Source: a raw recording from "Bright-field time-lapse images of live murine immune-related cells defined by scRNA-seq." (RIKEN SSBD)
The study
The depositors filmed single live mouse cells in bright field, then isolated each with an automated cell picker and assigned its type by single-cell RNA sequencing. One set covers three cell lines (T cell, leukemia, hematopoietic progenitor); the other covers primary blood CD4+ T, CD8+ T and B cells.

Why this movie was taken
It is one of many single-cell recordings in a collection pairing label-free images with sequencing-defined type. This cell was assigned to the leukemia line; imaging the three lines as a mixture is inferred from the file name. Nikon Ti2-E inverted microscope, 20x objective, one focal plane; grey levels are optical contrast and depend on focus, not a reporter. 30 frames, 1 min apart, 0 to 29 min. The field is a 32 x 32 µm crop, enlarged 4x to 400 x 400 px (0.08 µm per pixel), with fixed contrast and no frames dropped or averaged. The crop appears re-centred on the cell in each frame (inferred), so travel cannot be read from position. No treatment or control is recorded; medium, temperature and substrate are unknown.

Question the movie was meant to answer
None is stated for this movie; it can be asked whether, and how, the cell's outline, surface and internal texture change over 29 min.

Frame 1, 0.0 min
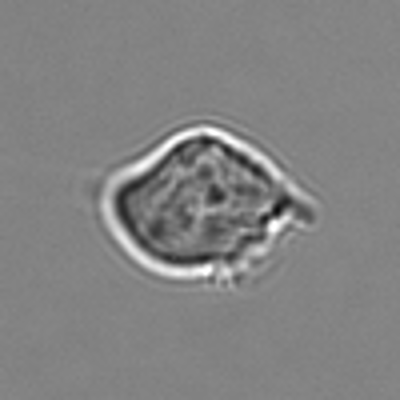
This is a single mouse leukemia-line cell, a blood-lineage cell that normally grows in suspension or only loosely attached. In cells of this kind a large nucleus usually fills most of the volume, leaving a thin layer of cytoplasm with mitochondria and vesicles. Beneath the membrane lies a cortex of actin and myosin II: its contraction tends to round the cell, while local actin assembly pushes out ruffles, microvilli or lamellipodia, and weak spots can bleb. With no label and no recorded treatment, the movie probes how this cortex behaves spontaneously over half an hour, through refractive contrast alone.

The cell is already polarised rather than round. Its body, roughly 12 to 14 µm across, has a smooth, taut contour over most of its perimeter, but one flank is jagged with small folds and short projections, and next to it the cell tapers into a pointed extension. That asymmetry suggests cortical activity or excess membrane concentrated on one side; whether this is a leading edge or a trailing, uropod-like rear cannot be told from one frame. The sharp boundary and textured interior suggest an intact cell. The compact dark spots inside could be nucleoli, vesicles or granules, and no nuclear envelope is clearly resolved.

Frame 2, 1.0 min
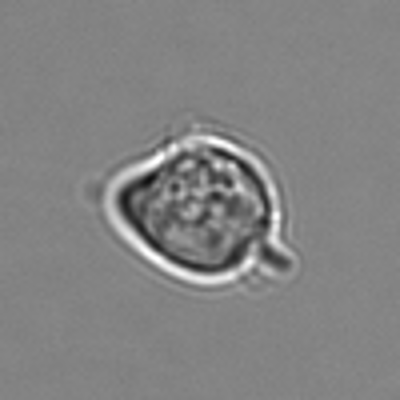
The cell has reorganised its surface within a minute, fast enough for actomyosin contraction and actin turnover but too fast for growth. The ragged flank has become mostly smooth and convex. The pointed extension, which merged gradually with the body, is now a blunt stalk about 3 µm long and 1.5 µm wide that meets it at a sharp shoulder. Cortical contraction probably drew the body in around the base of the extension, while the folds were retracted or flattened into the rounding surface. Rolling of a loosely attached cell could contribute, since the stalk also sits at a different angle.

The opposite end has narrowed, and a little roughness now interrupts the flank beside it, so surface activity is not confined to one site. A tapered body with a stalk recalls a uropod, but with travel hidden, front and rear remain undecided.

Inside, small ring-like spots, probably vesicles or granules, stand out more clearly. They may have moved, or rotation or a focus shift may have brought them into view.

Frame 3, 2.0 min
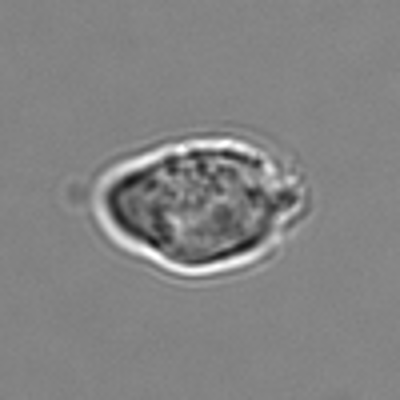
The cell has stretched along one axis and gathered its surface irregularity at one end, which fits an amoeboid shape change driven by uneven cortical contraction. It now spans about 17 µm including its ragged tip and has narrowed slightly to about 11 µm. The distinct stalk is gone. In its place, the same end carries a short, crumpled knob with small folds, so the stalk was probably drawn in or folded into it, though a turn of the cell could also hide it.

The opposite end is broad and smooth, and a shallow indentation has formed on one flank behind it, perhaps where the cortex is squeezing or the nucleus bulges beyond it. A smooth end opposite a knobbed one resembles the front and uropod of a migrating leukocyte, but this remains a guess without travel.

Inside, fine dark granules crowd one side, next to a smoother region with a rounded dark spot, possibly nucleus and nucleolus. A focus change could contribute to this new texture.

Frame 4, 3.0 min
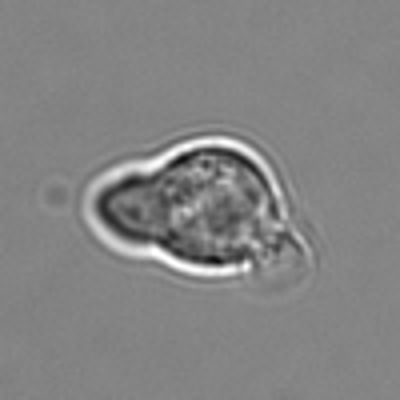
The cell now looks clearly divided in two: it has spread a thin, fan-like sheet at its formerly ragged end and squeezed its smooth end into a lobe. The crumpled knob has given way to a sheet about 5 µm across, faint and nearly free of granules. That suggests a flat lamellipodium pushed out by branched actin assembly, with organelles held back at its base; a thin-walled bleb is possible, but the folds at its root favour a sheet.

At the opposite end, last minute's shallow indentation has deepened into a waist on both flanks, setting off a lobe about 5 µm long. Actomyosin contraction probably tightens this neck, perhaps just behind the nucleus, and the lobe holds few granules beyond one dark spot.

The earlier guess that the smooth end was the front now looks reversed. Migrating leukocytes normally carry an actin-rich lamellipodium in front and a uropod behind (PMC2808253), so the ragged end is more likely leading and the lobe uropod-like. A small particle beyond the lobe says nothing about travel: its gap from the cell widened by less than 1 µm while the lobe itself changed shape.

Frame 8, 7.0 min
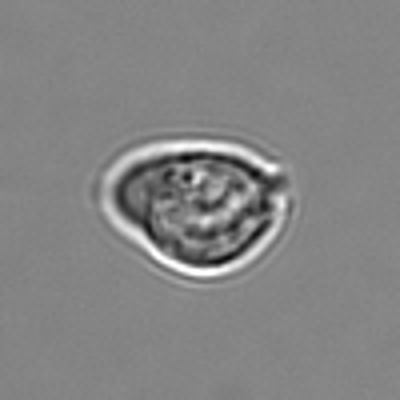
The cell has drawn its sheet back in and taken a lemon shape, about 15 µm long instead of 18, after passing through a shorter, rounder state of about 14 µm at 6 min. Its protrusions proved short-lived: the fan collapsed to a spike within a minute, a second faint sheet appeared beside it at 5 min and was gone by 6, and only a narrow, crumpled tip remains. Yet the main spikes and sheets since 0 min have all formed on the same side, so individual protrusions fail while the polarity beneath them holds. Local bursts of actin assembly biased to that side would fit, perhaps failing because adhesion is weak. The body meanwhile bulged toward one flank, then the other, probably as uneven cortical tension pushed cytoplasm about.

The waist is now only a shallow dent on one flank, and the lobe has shortened into a smooth, granule-poor cap. Curved dark bands beside it may be nuclear folds or crowded organelles, though thickening or focus could also bring them out.

The small particle has stayed within about 3 µm of this end since 0 min, as debris stuck to the cell would, so its position cannot show which end leads.

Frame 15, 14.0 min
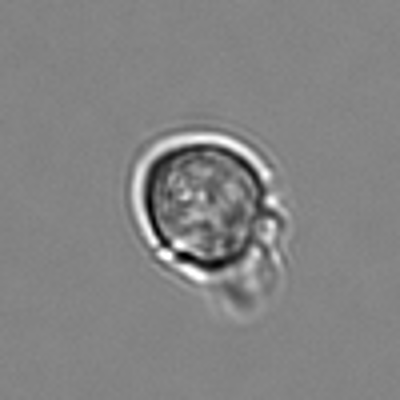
The cell has abandoned the protrusive side it kept for ten minutes, while rounding its main body and confining its excess membrane to a thin, folded veil. At 10 min it was a smooth oval about 15 µm long, still ruffled at its usual end. The smooth cap and shallow waist are now gone, and the body is nearly circular, about 11 µm across. Even cortical tension would produce this rounding, though tilting of the long axis toward the viewer could also shorten it.

At 11 min a narrow stalk came from the formerly smooth end. The cell had almost no protrusion at 12 and a ragged, faint edge on a third side at 13, and the present veil, reaching about 4 µm, lies back toward the original side. Branched actin probably drives the ruffled veil, though blebbing cannot be excluded. Such jumps within a minute mean that either the protrusive site is being chosen anew or the cell is rolling. The internal bands ran toward the protrusion at 11 and 13 min and are now lost in mottled texture, perhaps a folded nucleus or an organelle-filled cleft turning with the cell. Front and rear cannot be assigned during this interval.

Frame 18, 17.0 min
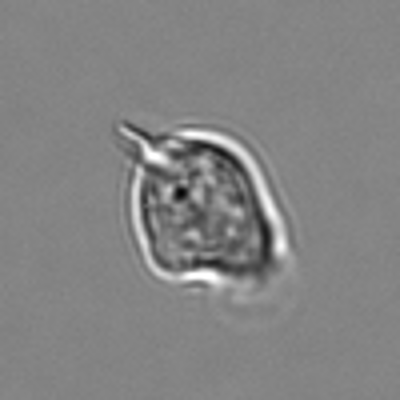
The cell keeps cycling between rounding and stretching, so the near-circular body at 14 min was a passing state rather than settled, even cortical tension. At 15 min it stretched to about 17 µm, and granular cytoplasm filled a broad taper where the veil had been. By 16 min it was a compact body about 12 µm across, with ruffles on another flank. Contraction probably drove the shortening, though tipping on end would also foreshorten it, and the much stronger edge contrast suggests a change in height or focus.

Now the cell carries two unlike protrusions at opposite ends: a straight, narrow spike about 3.5 µm long, and a faint, granule-free sheet beside a shallow dent. The sheet is probably a lamellipodium; the spike could be bundled actin, a folded sheet seen edge-on, or a uropod-like tail. This pairing would fit renewed polarity, but rolling leaves it undecided. The dark spot near the spike may be the one seen at 15 min, a nucleolus or granule.

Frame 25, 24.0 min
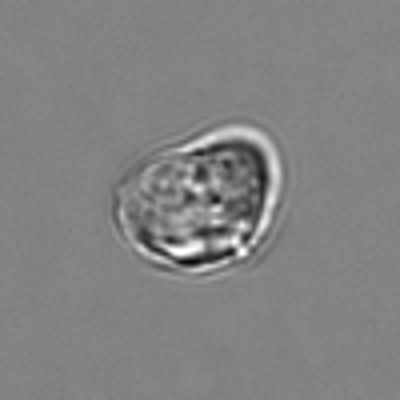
The cell is again compact, about 13 by 11 µm with no distinct protrusion, after settling into a new polarity and stretching along it. From 18 to 20 min a dark stalk stood opposite a smooth cap, with a faint sheet beside it at 19. The axis turned by roughly 50° as the body lengthened to about 18 µm. At 21 min the cell spanned roughly 19 µm, with a broad lobe on one side and a straight spike about 5 µm long on the other. The lobe held granular cytoplasm, so it was a bulge of the cell body, probably squeezed out by uneven cortical tension, rather than a thin lamellipodium.

Within a minute the cell lost both extensions, probably by contraction, though rolling could hide the spike. The former lobe side then frayed into small folds, drew down to a nub, and is now a faint, blunt margin, while the opposite end stayed broad and smooth from 22 min. Apart from the disturbance at 21 min, a smooth cap has faced a stalk, folds or a thin margin since 18 min. That suggests one slowly turning axis rather than unrelated bursts, although slow rolling could also turn it.

Strong bands now follow one flank, as at 20 min, probably a membrane fold or cleft, although focus could sharpen them. The intact margin and continued remodelling argue against damage.

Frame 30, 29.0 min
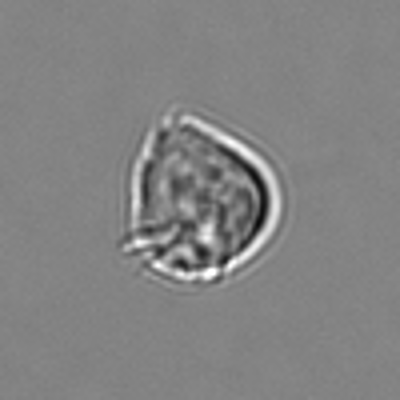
The cell has kept its surface remodelling at one end while the opposite end stays broad and smooth, so polarity has held through these five minutes despite large changes in length. At 25 min it stretched to about 19 µm, as long as at 21, with a slight waist and paired spikes at the active end. By 26 it was about 14 µm long with only a small ruffle there. The same end grew a cluster of knobs and folds at 27, narrowed by 28 to thin spikes beside a faint veil, and now carries a short point, with a second roughened corner on the flank. Local actin assembly could drive the folds, but a contracting, uropod-like rear gathering excess membrane would look similar. A faint straight line, barely above background, leaves the smooth end from 27 to 29 min; a retraction fibre there would favour the smooth end as the rear.

The body went from dented to wedge-shaped to a smooth egg and is now angular, about 14 by 12 µm, as expected if cortical tension keeps shifting. Paired bands run inward from the point, supporting a membrane fold or cleft over a fixed organelle.

A central dark spot, visible from 25 to 28 min, is probably a nucleolus or vesicle; rolling or focus could explain its loss. After 29 minutes the cell remains sharply bounded and active, with neither sustained rounding nor division.

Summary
This single leukemia-line cell remodels its surface throughout the movie, probably as actomyosin contraction gathers the cortex while local actin assembly pushes out folds and sheets. Individual protrusions last a minute or a few, but the side they form on lasts longer. From 0 to 10 min nearly all formed on one side, opposite a smooth end: a jagged flank and pointed extension at 0, a thin sheet facing a waisted lobe at 3, a second sheet at 5, ruffles at 10. From 11 to 17 min the site jumped: a stalk at the formerly smooth end (11), a folded veil on a rounded body about 11 µm across (14), then a spike opposite a sheet (17). From 18 min a stalk, and later folds and spikes, faced a smooth cap again, on an axis that turned to roughly the reverse of the first. The cell stretched to about 19 µm at 21 and again at 25 min, shortening within a minute or so each time. No division or loss of the cell margin was seen. Molecular causes are inferred, because nothing is labelled.

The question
The movie answers this partly. Outline and surface clearly change: compare the ragged flank at 0 min, the knob at 2, the lemon shape at 7, the spike and sheet at 17, the stretched body at 25 and the angular body at 29. The protrusive side is more persistent than chance order would give, with a break between 11 and 17 min. The kymograph supports repeated shifts of one flank over minutes, with a marked outward excursion around 14 to 15 min, but re-centring and rotation also move the edge along that line. Internal texture changes too, from fine granules at 2 min to curved bands at 7 and mottling at 17, yet rolling or focus could produce this. How the cell changes is only suggested: cycles of protrusion and retraction on a polarity that holds, breaks and re-forms. Migration, volume and mechanism cannot be judged; re-centring hides travel, and the small particle beside the cell kept close to it.

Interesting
1. The cell's spike at 17 min and point at 29 continue into bands running inside the body. A membrane fold or cleft may feed both, storing spare surface; a uropod-like tail or out-of-focus edge is possible. Confidence is moderate for the association, low for the cause. A membrane dye, F-actin reporter and fast z-stacks would test it.

2. The thin sheets are brief, clearest at 3, 5, 17 and 19 min. Excitable actin bursts or poor adhesion could explain this. Confidence is high that they are transient, low about why. Filming at seconds per frame on adhesive and non-adhesive surfaces, with and without Arp2/3 inhibition, would separate these.

3. Faint straight lines leave the cell near its smooth cap around 16 to 18 min and at its smooth end from 27 to 29. Another leukemia-line cell in the collection shows a much plainer strand from its smooth lobe, with ruffles opposite. These could be retraction fibres or membrane tethers, which would make the smooth end the rear. Confidence is low here, as the lines barely exceed background. Uncropped recordings and a membrane dye would test it.

